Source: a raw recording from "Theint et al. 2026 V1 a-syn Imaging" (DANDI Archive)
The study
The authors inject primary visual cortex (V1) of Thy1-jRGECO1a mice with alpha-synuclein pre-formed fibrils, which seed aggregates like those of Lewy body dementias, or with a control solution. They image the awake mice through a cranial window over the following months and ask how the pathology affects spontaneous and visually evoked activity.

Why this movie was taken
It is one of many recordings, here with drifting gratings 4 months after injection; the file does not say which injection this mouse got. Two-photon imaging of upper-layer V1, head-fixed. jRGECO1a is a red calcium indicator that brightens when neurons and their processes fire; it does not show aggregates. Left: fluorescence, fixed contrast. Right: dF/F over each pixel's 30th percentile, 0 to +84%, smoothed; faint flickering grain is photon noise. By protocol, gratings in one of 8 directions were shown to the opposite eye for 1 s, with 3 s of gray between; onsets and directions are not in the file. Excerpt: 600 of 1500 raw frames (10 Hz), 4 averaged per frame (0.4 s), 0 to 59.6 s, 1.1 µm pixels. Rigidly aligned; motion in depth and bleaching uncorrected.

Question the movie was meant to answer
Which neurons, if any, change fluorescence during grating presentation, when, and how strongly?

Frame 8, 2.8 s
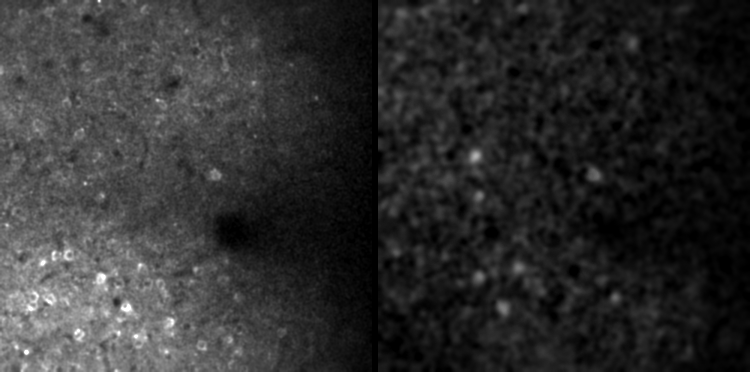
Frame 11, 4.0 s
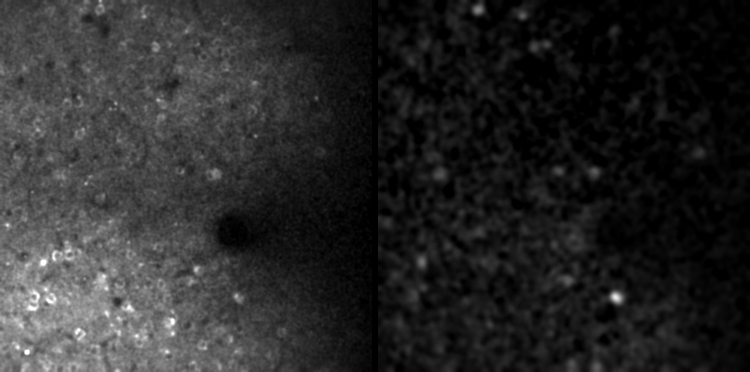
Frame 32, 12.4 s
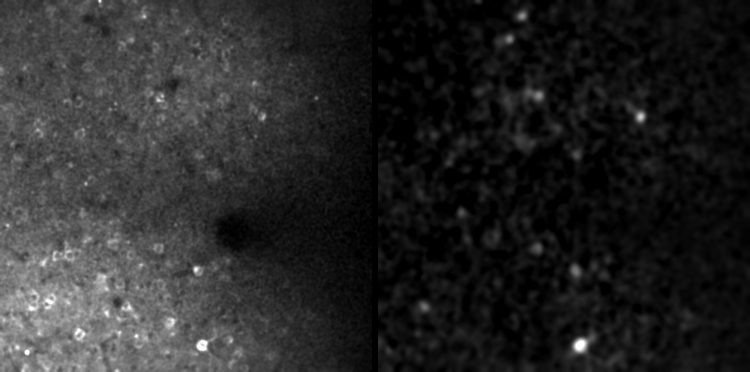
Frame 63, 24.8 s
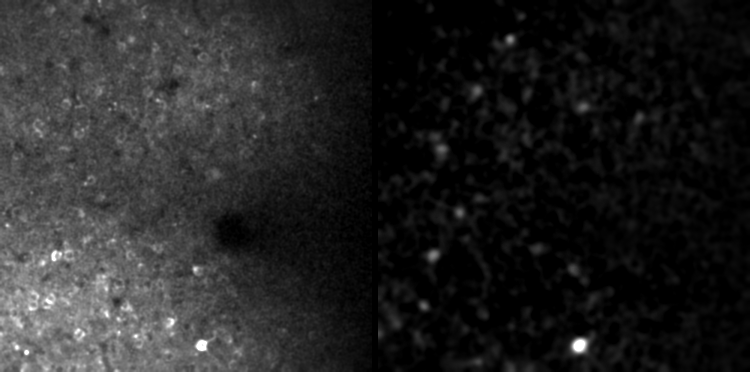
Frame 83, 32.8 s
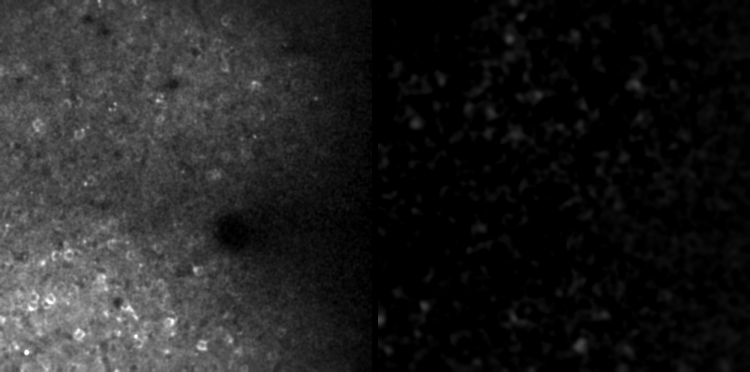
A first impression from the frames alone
The 'irregular' burster may be locked to the late part of the grating cycle. My notes called this cell off-rhythm because its intervals vary. Folded on the 4 s cycle (0.4 s = recurring screen-light brightening), its rises near 3.2, 10.8, 23.5, 35.2, 39.6, 42.4, 50.8, 55.2 and 59.2 s fall at about 2.4 to 3.6 s of the cycle; only 29.6 and 44.8 s clearly do not. Four of ten phase bins hold nine of eleven listed rises, where about four or five would be expected without locking. Skipped cycles and phase jitter would make a late, unreliable response look irregular. Possible causes are an offset response, rebound after inhibition, or firing during gray that gratings suppress. The window was chosen after seeing the data, so this is a hypothesis that weakens the earlier reading.

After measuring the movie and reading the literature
Does one neuron fire between grating flashes?
One mouse visual-cortex neuron that seemed to fire at random put 10 of its 13 bursts in one minute into the later part of the gray pause between moving-stripe stimuli, but the tests of that timing are only borderline and its cause could not be tested.

True grating onsets and the rest of the recording are not available, so the decisive tests could not be run. What follows is one neuron over fifteen cycles.

The stimulus clock is well supported. Stray light in the dark edge peaks at phase 0.4 s in 14 of 15 cycles. Sixty-two of 99 activity-selected ROIs are modulated at 4.0 s, against 3-8 at six other periods; both other grating movies opened show this and both black-screen movies do not. ROIs of the ON type peak at 0.4-1.2 s, so the light probably marks onset; this is inference.

The bursts are real: they fill one soma and not the neighbouring one. Automatic detection places 10 of 13 at phases 2.4-3.6 s, so the description stands. Its strength is borderline. Four seconds is the largest of the cell's 75 Fourier bins, and rotating each cycle independently gives p=0.04. But choosing the window afterwards matters: the best four bins of eleven random events hold 6.8 on average, so nine of eleven has p=0.049. Across detection thresholds the corrected values run from 0.02 to 0.22. Windows chosen on half the cycles and tested on the rest give 0.08, 0.07, 0.34 and 0.005; the active stretch, cycles 5-14, gives 0.21; global regression gives 0.14, and 2.65 s folds the events equally well. The suggested circular-shift control is uninformative, since sixty seconds is exactly fifteen cycles.

If the bias is real, it is a trough around the grating with diffuse firing in gray. Bursts come at least a second after the inferred offset, which argues against a brisk offset response; suppression, slow rebound and anticipation remain untested. In this field 36 of 99 ROIs are late, against 34 of 200 non-cell spots (p=0.0003). After global regression this is 26 of 99 against 30 of 200 (p=0.027), and it does not repeat in mouse 271 (p=0.33). So a late-preferring group is suggested in this movie, partly by shared signal, and is not a general finding. Our neuron does not follow that group from cycle to cycle (r=-0.14).

Averaging four frames cannot create a 4 s rhythm. The choice of this minute and this cell could inflate one.

Gray-period subpopulations in mouse V1 layer 2/3 are already described (PMC10849505). The source paper could not be read. 

Verdict: "irregular, possibly gray-biased" is fair; "stimulus-locked" is not shown.

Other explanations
1. No locking (0.27). For: window-corrected p 0.02-0.22; cycles 5-14 alone p=0.21; 2.65 s fits as well; biggest burst off-phase. Against: 4 s was set by an independent clock and is this cell's top Fourier bin; over half of ROIs in the field are modulated at it.

2. Brisk offset response or rebound (0.08). For: follows the grating. Against: with a 1 s grating starting near phase 0-0.4 s (inferred), offset is at about 1.0-1.4 s, while 10/13 bursts peak at 2.4-3.6 s. A slow, jittered rebound is not excluded. Some ROIs do rise at 1.2-1.6 s.

3. Anticipation of the next grating (0.03). For: fixed schedule; gray-period ramping is described (PMC10849505). Against: bursts scatter and often end before onset; no omitted gratings to test.

4. Artefact: stray light, neuropil, neighbour, axial motion (0.07). For: the global field dips at phase 1.2-1.6 s; global regression takes the cell to p=0.14; 34/100 and 80/200 non-cell spots in this movie are also 4 s modulated. Against: single bursts are confined to this soma and correlate little with global (0.18) or stray light (-0.12). The bursts are not artefactual; part of their apparent phase bias could be.

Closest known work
Nearest: PMC10849505 (passages opened), two-photon imaging of mouse V1 layer 2/3 with gratings and fixed gray gaps. Same: gray-responsive cells, one subpopulation active about 300 ms into gray and one ramping to the end of the 800 ms gray. Differs: sequences, hundreds of trials, known timing, no synuclein model. Left as new: only a slower, jittered example in a 3 s gap, not firmly established.

PMC8114876 (passages opened): inclusion and reliability criteria change which L2/3 cells count as responsive; no late class in the passages read.

PMC7092962 (abstract and passages): about half of mouse V1 neurons respond to gratings; no late cells in the passages read.

PMC8643497 (passages opened): fibril-injected mice, somatosensory cortex, raised spontaneous activity; no gratings.

PMC7237886 and PMC6971207 (passages opened): grating plasticity; no matching class in the passages read.

Abstract only: PMC5519560, neuropil responses to gratings.

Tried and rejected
Circular shifts, as proposed: cannot work, because the clip is exactly 15 cycles and R is 0.518 under every shift. Replaced by interval shuffle, random placement and per-cycle rotation.

Held-out splits: inconsistent (p 0.005-0.34), reported against the claim.

Matching the cell in two other movies of mouse 458: no reliable match (best NCC near the cell 0.17-0.21).

Counting modulated ROIs as proof of cell responses: rejected, because 29-34 of 100 non-cell spots in grating movies, and 7 of 100 in one black-screen movie, pass the same test. Late clustering as a general property of grating movies: rejected, not repeated in mouse 271.

The a check script stopped in the 3-month black-screen movie (a formatting error) before its global-regressed line and before the 1-month movie; the reported lines are complete.

Averaging and excerpting: 4-frame averaging sets 0.4 s timing and cannot create a 4 s rhythm; display clipping removes peak heights; choosing this 60 s of 150 s, and this cell, could inflate apparent locking, and that is not excluded.

